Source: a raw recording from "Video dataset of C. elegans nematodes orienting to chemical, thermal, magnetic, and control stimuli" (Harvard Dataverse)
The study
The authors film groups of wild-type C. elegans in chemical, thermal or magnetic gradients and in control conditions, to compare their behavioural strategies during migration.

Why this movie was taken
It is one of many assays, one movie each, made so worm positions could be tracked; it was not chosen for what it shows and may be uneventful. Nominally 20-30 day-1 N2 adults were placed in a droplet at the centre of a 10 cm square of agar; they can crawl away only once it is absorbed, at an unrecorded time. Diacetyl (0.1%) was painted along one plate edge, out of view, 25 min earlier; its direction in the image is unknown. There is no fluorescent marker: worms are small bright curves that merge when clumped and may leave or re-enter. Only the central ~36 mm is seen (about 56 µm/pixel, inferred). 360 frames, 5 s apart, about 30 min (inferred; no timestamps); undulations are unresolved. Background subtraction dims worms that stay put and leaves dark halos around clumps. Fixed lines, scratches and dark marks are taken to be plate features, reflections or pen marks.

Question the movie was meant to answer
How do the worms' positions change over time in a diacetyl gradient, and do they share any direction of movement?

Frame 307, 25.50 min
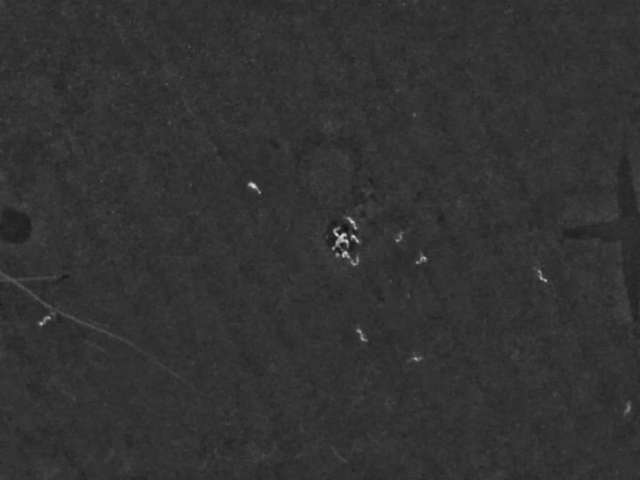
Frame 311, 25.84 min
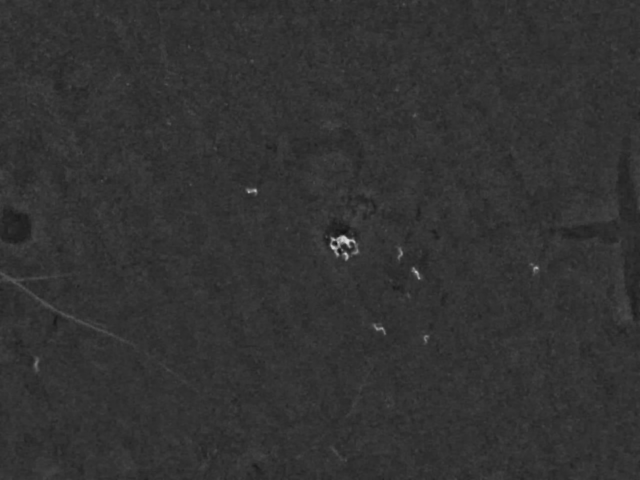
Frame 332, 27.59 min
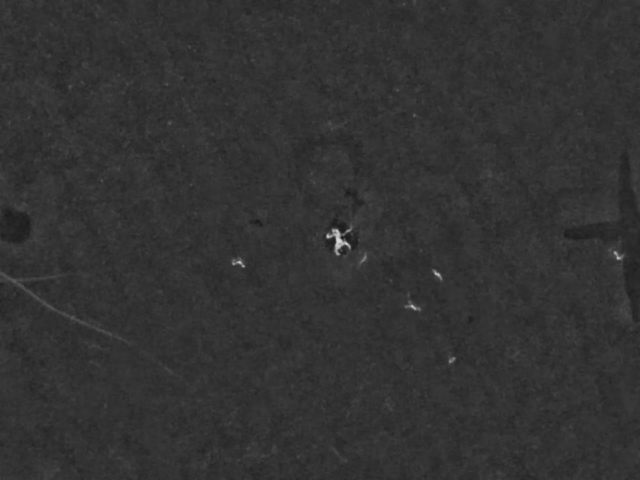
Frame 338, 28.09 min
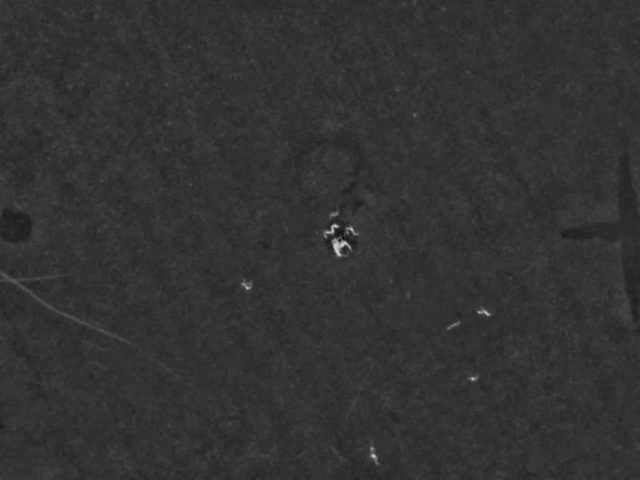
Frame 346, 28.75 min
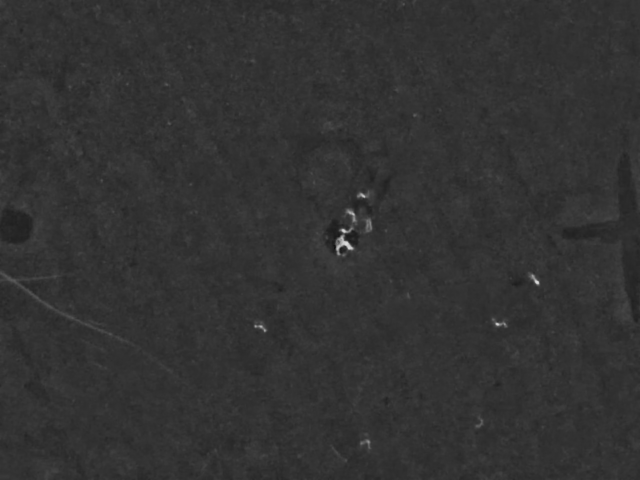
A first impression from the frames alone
A lone worm sweeps roughly a quarter-circle around the group at nearly constant distance. Seen in the sheets: if the sightings are one worm, its bearing around the group changes by roughly 95 to 100 degrees over about 4.4 min, while its distance stays near 5.5 to 7 mm. The notes record only steps 'across the outward direction'. The first half also fits a straight tangential run. The second half bends toward the group, which keeps the distance from growing much. A worm earlier circled about half the group within 3 mm, and a re-entering worm arced at about 8 mm. Inference: worms may follow a contour of something centred on the release point, such as residual liquid, buffer salts or worm-derived chemicals. Steering balanced between the group and another cue, a ventral or dorsal turning bias, and chance are alternatives.

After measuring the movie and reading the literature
A worm's wandering path only resembles orbiting
One worm did travel about a quarter of the way round the group at roughly constant distance, but its path fits a slightly bent passing line better than a circle round the group, and the other worms we could measure showed no general tendency to circle.

Two tests this claim needs are missing. No plate with residue but no group exists to compare, and the two same-condition movies opened gave no 4.4-min tracks to test. What follows concerns one worm and the worms that could be tracked.

Seen: a single animal, with no competing object within 77 px, changes bearing round the group by 99 degrees over frames 307-360 while staying 5.1-7.8 mm away. The image does not drift. The observation is real.

The shape is not that of an orbit. The worm had left the clump, looped, returned and run outward. It dithered for about 45 s, then travelled down the image past the group. Distance fell and then rose. A straight chord between the endpoints sweeps the same 99 degrees with radius scatter 0.79 mm, against 0.68 observed. The best circle is centred 4.4 mm from the group. Choice of start matters: from frame 290 the scatter is 1.48 mm, so excerpting helped to make the distance look constant.

How unusual is it? Random headings of the same path give such a small scatter 5% of the time. Real paths of 22 other worms, moved to this start, give both scatter and sweep 0.5% of the time, although 9 of 22 can do it at some heading; allowing for choice among 11 tracks gives about 6%. Shuffled paths give 0-2%. The path is therefore somewhat unusual and I cannot call it typical. The worm's own 2-min window ranks 0.03.

Other worms decide it. If the release point organised movement, radius holding should be over-represented. It occurs in 6 of 68 two-minute windows across six movies, against 10% expected; 40 of 40 synthetic circling windows were detected. Full-length repeats: 0 of 8 moving worms in three other movies. Against my reading, 6 of 22 tracks in one no-stimulus movie made shorter sweeps of 50-63 degrees at 6.5-10 mm, though 0 of 8 did in this movie; and LINCTX_10 steps were 67% tangential, from nine steps. A shared direction is not evident either: 1 of 5 other moving worms headed within 45 degrees of this one. Following an earlier trail is no better than chance.

The dataset record describes no individual path; the preprint could not be read. The nearest paper opened, PMC2982830, reports arcs and heading memory of minutes in worms off food. Nothing is left as new beyond where this one run passed.

Untested: cause, gradient relation and body side. Ordinary search is the inference, at about 80%; a contour cue remains possible at about 5%.

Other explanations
1. Contour following of a cue centred on the release point, about 6%. For: SD low for one path; sub-runs 73-92 degrees from outward in frames 316-360; some shorter sweeps in LINCTRL_10 (6 of 22 tracks). Against: best centre 4.4 mm off; 6.7% of 4,923 arbitrary centres fit as well; 6 of 68 windows, no excess; 0 of 8 other tracks in main swept 50 degrees at 6.5-10 mm; another worm here looped around a point away from the group (by eye).
2. Shared directed run in the plate frame, such as along the diacetyl gradient, about 5%. For: line-like. Against: this worm headed -81 degrees; of the 5 other tracks moving at least 5 mm in frames 300-360, 1 was within 45 degrees of that (-52) and the others headed -2, 1, 11, 62. Gradient direction unknown, so crossing the gradient is untestable. Balance of group and gradient cues is likewise untested.
3. Dorsal or ventral curving bias, about 6%. For: broad 10 mm arc. Against: wavering and two reversals. Body side unresolved, so not testable.
4. Following an earlier worm's trail, about 2%. For: frames 331-340 nearly all within 5 px of an earlier track. Against: whole path 18.5% versus 16.9% for rotated paths.
5. Identity swap or drift, about 1%: excluded by checks.

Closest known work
Nearest: PMC2982830 (opened in part): off-food C. elegans keep heading memory for two minutes or more between abrupt turns, with 'an abundance of arcs'. Same: gently curved runs over minutes. Differs: single tracked worms, no group or gradient reference. Left as new: only that one such run happened to pass round a group, which is not a finding.
PMC3818405 (opened in part): directional courses over tens of minutes without an external cue in 1-day adults. Differs: longer times, single worms.
PMC5662291 (opened in part): runs and turns; exploration along and across gradients little affected by directed movement. Differs: thermal and salt gradients, population statistics.
No paper found on worms circling a clump or droplet residue (listings only).

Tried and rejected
Identity swap; drift (main has a frame-difference jump every 10 frames, probably video keyframes, inference). Trail following. Tangential bias. Contour holding with synthetic positive control. Centre scan. Transplanted real paths, window choice, shared heading, sweeps at two radii.
Excerpting: yes, it contributed. Starting at frame 307, the outer point of the worm's run, makes distance look steady; from 290 it varies twice as much. Background subtraction and 5-s sampling cannot make a 10 mm displacement of an unambiguous worm (inference).
Reader's other examples: no automatic track in main swept 150 degrees at 1.2-3.6 mm (0 of 8) or 50 degrees at 6.5-10 mm (0 of 8). The clump breaks tracks, and a visible loop at the clump's upper left was not followed by hand, so these examples are neither confirmed nor refuted.
First tracker linked too short and misplaced one origin; replaced in a check. Tracks elsewhere remain fragmented.

